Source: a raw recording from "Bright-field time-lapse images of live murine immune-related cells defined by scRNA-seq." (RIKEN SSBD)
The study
The depositors filmed single live mouse cells, then isolated each with an automated cell picker and profiled it by single-cell RNA sequencing, which gave its type. One set covers three cell lines (T cell, leukemia, hematopoietic progenitor); another covers primary CD4+ T, CD8+ T and B cells from blood.

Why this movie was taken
It is one recording of many, in a collection pairing label-free movies with sequencing-defined cell types; it was not chosen for a particular event. It shows one cell typed as the T cell line, imaged in a mixture of the three lines (inferred from the file name). Greyscale bright field, one focal plane, 20x objective; brightness is optical contrast and depends on focus, not a reporter. 30 frames, 1 min apart, 0 to 29 min. The field is a 32 x 32 µm crop, enlarged 4x to 0.08 µm per pixel, so the enlargement adds no real detail. Contrast is fixed; no frames were dropped or averaged. The crop appears to be re-centred on the cell (inferred), so travel across the dish cannot be read. No treatment or stimulus is recorded; medium, temperature and substrate are unknown.

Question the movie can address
What are the outline, surface and internal texture of this cell like, and do they change or stay the same over 29 min?

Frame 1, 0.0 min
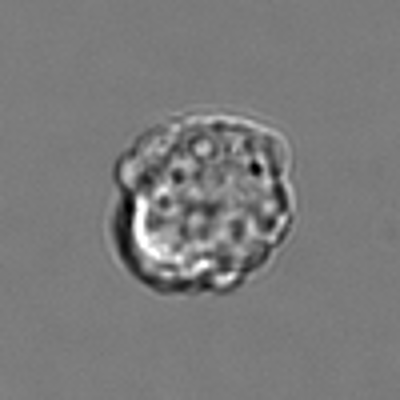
This is a single cell from a mouse T cell line, a cycling relative of the lymphocytes that patrol blood and lymph nodes. In such cells a large nucleus usually fills most of the volume, leaving a thin shell of cytoplasm for mitochondria, lysosomes, vesicles and lipid droplets. Beneath the membrane, an actin-myosin cortex holds the cell round. Where the cortex pulls unevenly or lets go of the membrane, the surface can ruffle or bleb within seconds to minutes. With no stimulus recorded, the movie asks how much of this remodelling the cell does on its own in half an hour.

At the start the cell is rounded and intact, with no long protrusion or clear front and rear. It measures about 14 µm across, roughly twice a resting primary T cell, as expected of a growing line. Its cortex is not smooth: low lobes bulge from one shoulder, a thin, pale margin caps the adjacent side, and small notches interrupt the opposite edge. These could be blebs or short ruffles; one frame cannot separate them. Inside, compact granules and a ring-like body, probably vesicles or lipid droplets, lie amid coarse mottling. No nuclear boundary is distinguishable, so the cell-cycle stage stays open.

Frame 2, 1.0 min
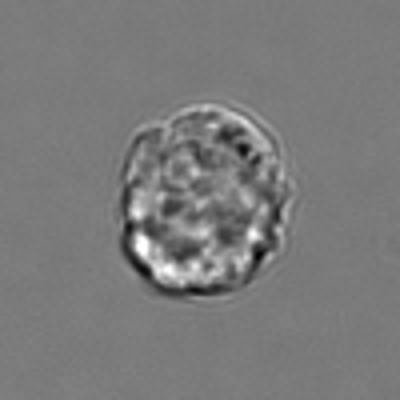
The cell reshapes its surface within a single minute, so its cortex is active without any recorded stimulus. The small lobes on one shoulder have given way to a single broader, smoother bulge, separated by a cleft from the pale cap, which now domes outward. The notched, lobed margin at the opposite end has evened out, while one flank has become ragged with short projections. The cell is also slightly narrower and longer, with no clear front and rear.

Such speed fits actin-myosin remodelling, in which local pulling and membrane release raise and withdraw blebs or ruffles. The interior has changed too: the ring-like body is no longer recognisable, and dark granules now cluster beneath the cap. Most granules cannot be matched between frames, so the cell may have rolled or shifted in focus, which could account for part of the surface change. Blebs and ruffles remain unresolved at one-minute spacing.

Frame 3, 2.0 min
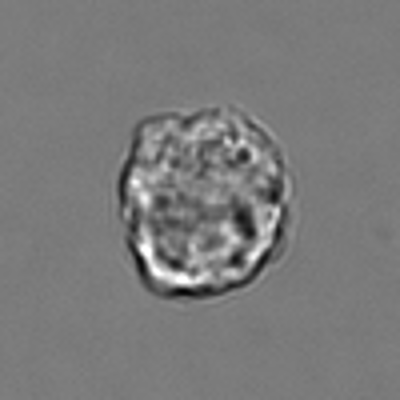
The cell keeps redistributing its surface while its overall size stays about the same, which fits a cortex that relaxes in one place and pulls in at another. The shoulder bulge persists and has widened, lifting its corner outward, while the neighbouring cap has lost its smooth dome and pale margin. The cleft between them is now a shallow dent, shifted toward the cap. The ragged flank has largely smoothed, leaving only a faint, low swelling, so its short projections lasted no more than a couple of minutes. In other cells, blebs fill and are drawn back by new actin and myosin on this timescale, but ruffles can be as brief.

Inside, the granule cluster beneath the cap is no longer distinct; one round, rimmed body lies there, perhaps one of those granules, probably a vesicle or lipid droplet. An elongated dark patch has appeared deeper in the cell. Organelle movement, rolling or a focus shift could each explain this. No lasting front has formed.

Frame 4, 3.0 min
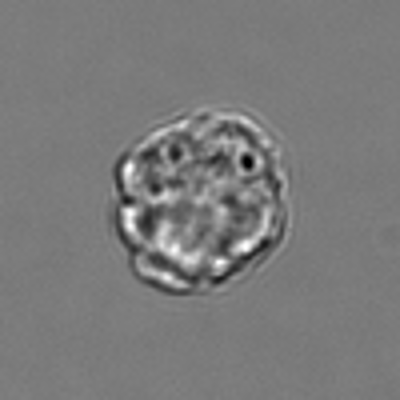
The cell has withdrawn one protrusion and set off another within a minute, so its cortex is still remodelling at several sites while overall size holds. The shoulder bulge has flattened into a slanting edge, and the dent beside the cap is nearly gone. At the opposite end, a shallow lobe about 5 µm long is now divided from the cell body by a dark inner line, and a notch splits the nearby flank.

The line could be old cortex left beneath lifted membrane, as in blebs of other cells, or simply a fold or overlapping ruffle. The lobe's outer margin lies close to the previous outline while the edge beside it has moved inward, so local contraction probably helped to define it.

The rimmed body beneath the cap has barely moved, which argues against large-scale rolling this time. It is darker, and a second rimmed granule stands out beneath the former shoulder; a small focus change could explain both, and the loss of the elongated patch.

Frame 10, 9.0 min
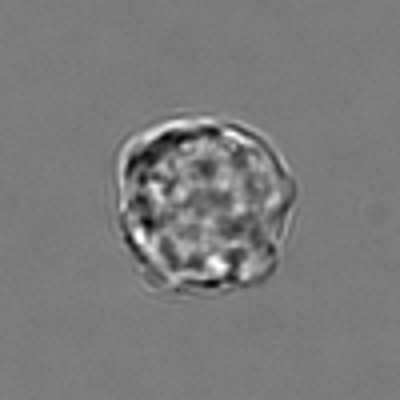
The cell is still remodelling its surface without settling on a front, so six minutes of activity have produced turnover rather than polarity. The divided lobe of 3 min was no longer set off at 4 min. By 5 min the whole cell had lengthened to about 15 µm from cap to far end and narrowed to 13 µm, with notches flanking the far end; by 6 min it was round and nearly smooth again. A pointed bulge then rose from the flank beneath the former shoulder at 7 min and persisted, blunter, at 8 min, joined by a lobe about 4 µm wide at the far end. Both are now gone, and the opposite flank carries a small pointed bulge and a rounded lobe with an indented margin between them. Short-lived protrusions at changing sites fit bleb-like release and retraction by the cortex, though ruffling is not excluded.

The dark rimmed body beneath the cap stayed recognisable until 7 min but can no longer be identified, probably because it left focus or the cell rolled. A dark crescent lined the cap-side flank at 6 min; one now lies beneath the former shoulder. It could be shifted cytoplasm, but tilt or focus could also produce it, so it is not evidence of polarity.

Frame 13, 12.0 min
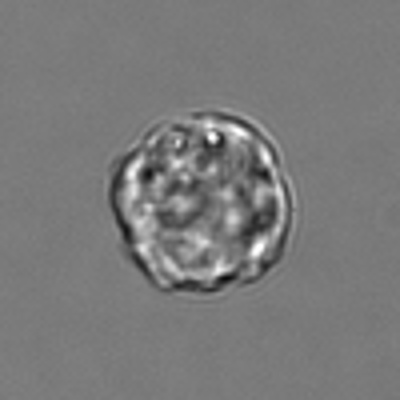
The cell makes and reabsorbs its most bleb-like protrusion so far, then rounds up again with no lasting front. By 10 min a smooth, pale, rounded lobe about 3 µm wide had risen between the former shoulder and the cap. By 11 min a broader dome had replaced it, and by 12 min that side is nearly even. Such a lobe fits membrane pushed off weakened cortex by internal pressure, then pulled back as actin and myosin reassemble beneath it, although a ruffle seen edge-on could look similar. The pointed bulge and rounded lobe of 9 min are gone too, leaving only small scallops at the far end.

Beneath the cap, a compact refractile body, probably a lipid droplet or vesicle, holds its place from 10 to 12 min, arguing against large-scale rolling. The dark crescent broke up and vanished as the margin's contrast partly reversed, so a focus or height change probably contributed, and the crescent need not mark lasting cytoplasmic organisation.

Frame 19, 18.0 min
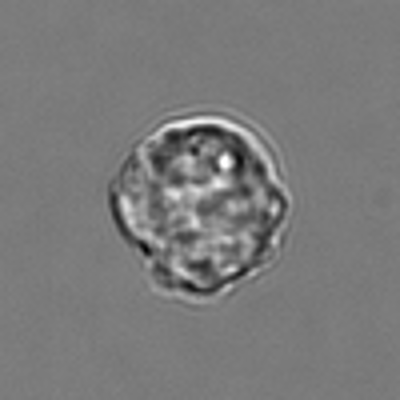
The cell has kept raising and withdrawing protrusions for another six minutes, still about 14 µm across and without a lasting front. At 15 min a broad bulge, standing out about 1 µm, pushed out one flank and the opposite flank dented inward, so the cell briefly looked lopsided; by 16 min the bulge was gone. By 17 min a rounded lobe stood lower on the same flank, and the far end was pinched off by notches. That lobe has now gone. A blunt corner stands about 2.5 µm nearer the cap, so it may be a new protrusion rather than the lobe's remnant, and the far end keeps only a small side lobe. Retraction within about a minute fits bleb-like release and recapture by actomyosin, with ruffling still possible. The inward flank behaves differently: since 16 min it has stayed flattened or notched toward the far end, so not every surface feature turns over at that pace.

The refractile body beneath the cap can probably be followed throughout, although its contrast varies, which argues against the cell having turned over. It moved about 1 µm inward between 16 and 17 min, through organelle movement or slight rolling, and now lies nearly 2 µm deeper than at 12 min. A smooth pale rim has covered the cap since 17 min. It may be a shallow, granule-poor bulge, but a focus change could brighten an edge similarly.

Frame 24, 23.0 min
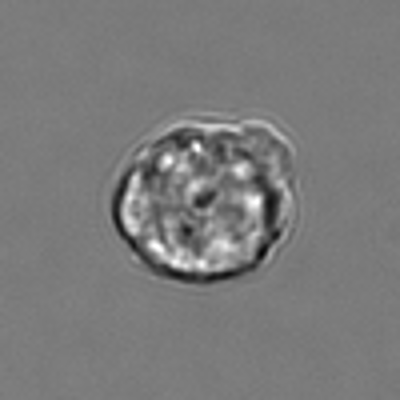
The cell keeps remodelling most of its surface but still sets no stable front. One feature outlasted the rest: the flank between the former shoulder and the far end, indented since 16 min, stayed flat or notched until 21 min, when the far end had drawn into a blunt wedge with that flank as its long straight side. It has since filled out, and the far end is now smoothly rounded. Sustained local contraction could hold a flank flat for several minutes, as could contact with the dish or a neighbouring surface; the movie cannot tell which. The cell measures about 14 µm across but only 13 µm from cap to far end, a modest shape change rather than clear volume loss.

A new bulge, about 4 µm wide, now rises between the cap and the flank that carried the 18 min corner. It holds few distinct granules, and a dark inner band separates its lower part from the granular interior. This fits a bleb lifting from the cortex, although a fold or overlapping ruffle could look similar.

A refractile body lay beneath the cap until 21 min, though it shifted by more than 2 µm between 18 and 19 min and now cannot be picked out securely among several bright granules. Rolling, a focus shift or organelle movement could each account for that.

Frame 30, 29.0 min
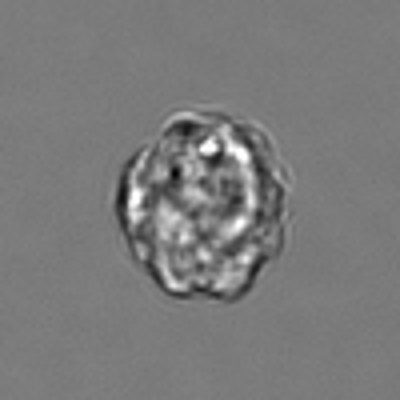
The cell ends the movie still raising and withdrawing protrusions at changing sites, with no lasting front. The 23 min bulge flattened by 24 min, when a granule-poor lobe about 4 µm wide swelled from the flank beneath the former shoulder and was gone a minute later. At 25 min the cell was elongated with a broad, square cap, and by 26 min a lobe 3 to 4 µm wide jutted from the far end. That lobe was almost gone a minute later, leaving the cell nearly round. By 28 min a lobe about 4 µm wide had risen at the cap with at least one dark granule inside, so cytoplasm with organelles had entered it. Now the cap bulges, a notch splits the far end, and a strip about 2 µm deep lines one flank outside the granular interior. The strip could be a broad bleb, with membrane lifted off the cortex, or an overlapping ruffle.

The cell is again long and narrow, about 15 by 13 µm, as it was at 28 min, after being elongated at 25 min and round at 27 min. Its proportions therefore swing back and forth, which fits shifting cortical tension, though rolling could contribute. A bright refractile body lies beneath the cap in every frame from 24 min, beside a second one at 25 and 26 min, possibly the one lost earlier; this argues against a complete turnover. Over 29 min the cell shows neither division nor obvious collapse.

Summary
A T cell keeps its round shape through a balance between internal pressure and a contractile actin-myosin cortex under the membrane. Local release or contraction of that cortex can raise a protrusion, and cortical repair can draw it back; in other cells blebs swell for 10–30 s and retract over 1–2 min (PMC4632591). This cell probably works that way throughout the movie, although no molecule is labelled. It starts rounded, about 14 µm across, with low lobes at one shoulder, and reshapes them within a minute. A divided lobe forms at the far end at 3 min and is gone by 4 min. Bulges stand out at 7–9 min, a smooth lobe rises beside the cap at 10–11 min, a flank bulges at 15 min, and further lobes appear at 17, 20, 23, 24, 26 and 28 min. Most last one to three minutes; the exception is one flank that stays flattened or notched from 16 to 21 min. The cell swings between nearly round and elongated, most clearly at 5, 25 and 28–29 min. A refractile body, probably a droplet or vesicle, lies near the cap from 10 to 21 min. No lasting front, division or obvious collapse appears.

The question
The movie answers partly. It answers clearly for outline and surface: the cell stays roughly round and 13–16 µm across, while its margin changes continually. Lobes at 0 min, a shoulder bulge at 2 min, a pointed bulge at 9 min, a blunt corner at 18 min, and a notch and flank strip at 29 min show this turnover. For texture, the interior stays granular throughout, but its pattern is rearranged almost every minute: neighbouring frames usually match no better than frames 12 min apart, whereas three other T-line cells in the collection match better from minute to minute. Organelle motion, rolling or focus shifts could each rearrange it. The refractile body is the main exception. Blebs and ruffles cannot be separated at one-minute spacing, and no nucleus is distinguishable. One cell cannot show what is typical of the line: of those three others, one reshapes its outline nearly as fast and two are clearly calmer.

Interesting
1. A protrusion may travel around the cell. A bright band just inside one flank shifts about 3–4 µm toward the cap from 13 to 15 min, as that flank bulges. Over the same minutes the refractile body and a bright patch near the far end keep their bearings, so rotation of the whole cell in the image plane does not explain it. It could be a moving cortical wave or bleb edge, or two separate bulges. Confidence is low to moderate. Imaging every few seconds in three dimensions with labelled actin and membrane would separate these.

2. The cell protrudes repeatedly without polarising. This could mean high cortical contractility with weak adhesion, a variable state within the line, or mild stress. In a human T cell line, blebbing driven by microtubule loss is reduced by ROCK inhibition (PMC2808253). I am confident of the turnover but not of its cause. Myosin or ROCK inhibition, an adhesive or chemokine-coated substrate, and a viability dye would test these.

3. The refractile body keeps its place beneath the cap while the surface turns over, and a similar body lies there from 24 to 29 min. It could be held by the cytoskeleton, perhaps near the centrosome, or confined between nucleus and cortex. Confidence is moderate for 10–18 min, lower after a jump of more than 2 µm at 18–19 min, and low for its later identity. Lipid-droplet, lysosome, nuclear and microtubule dyes would test this.

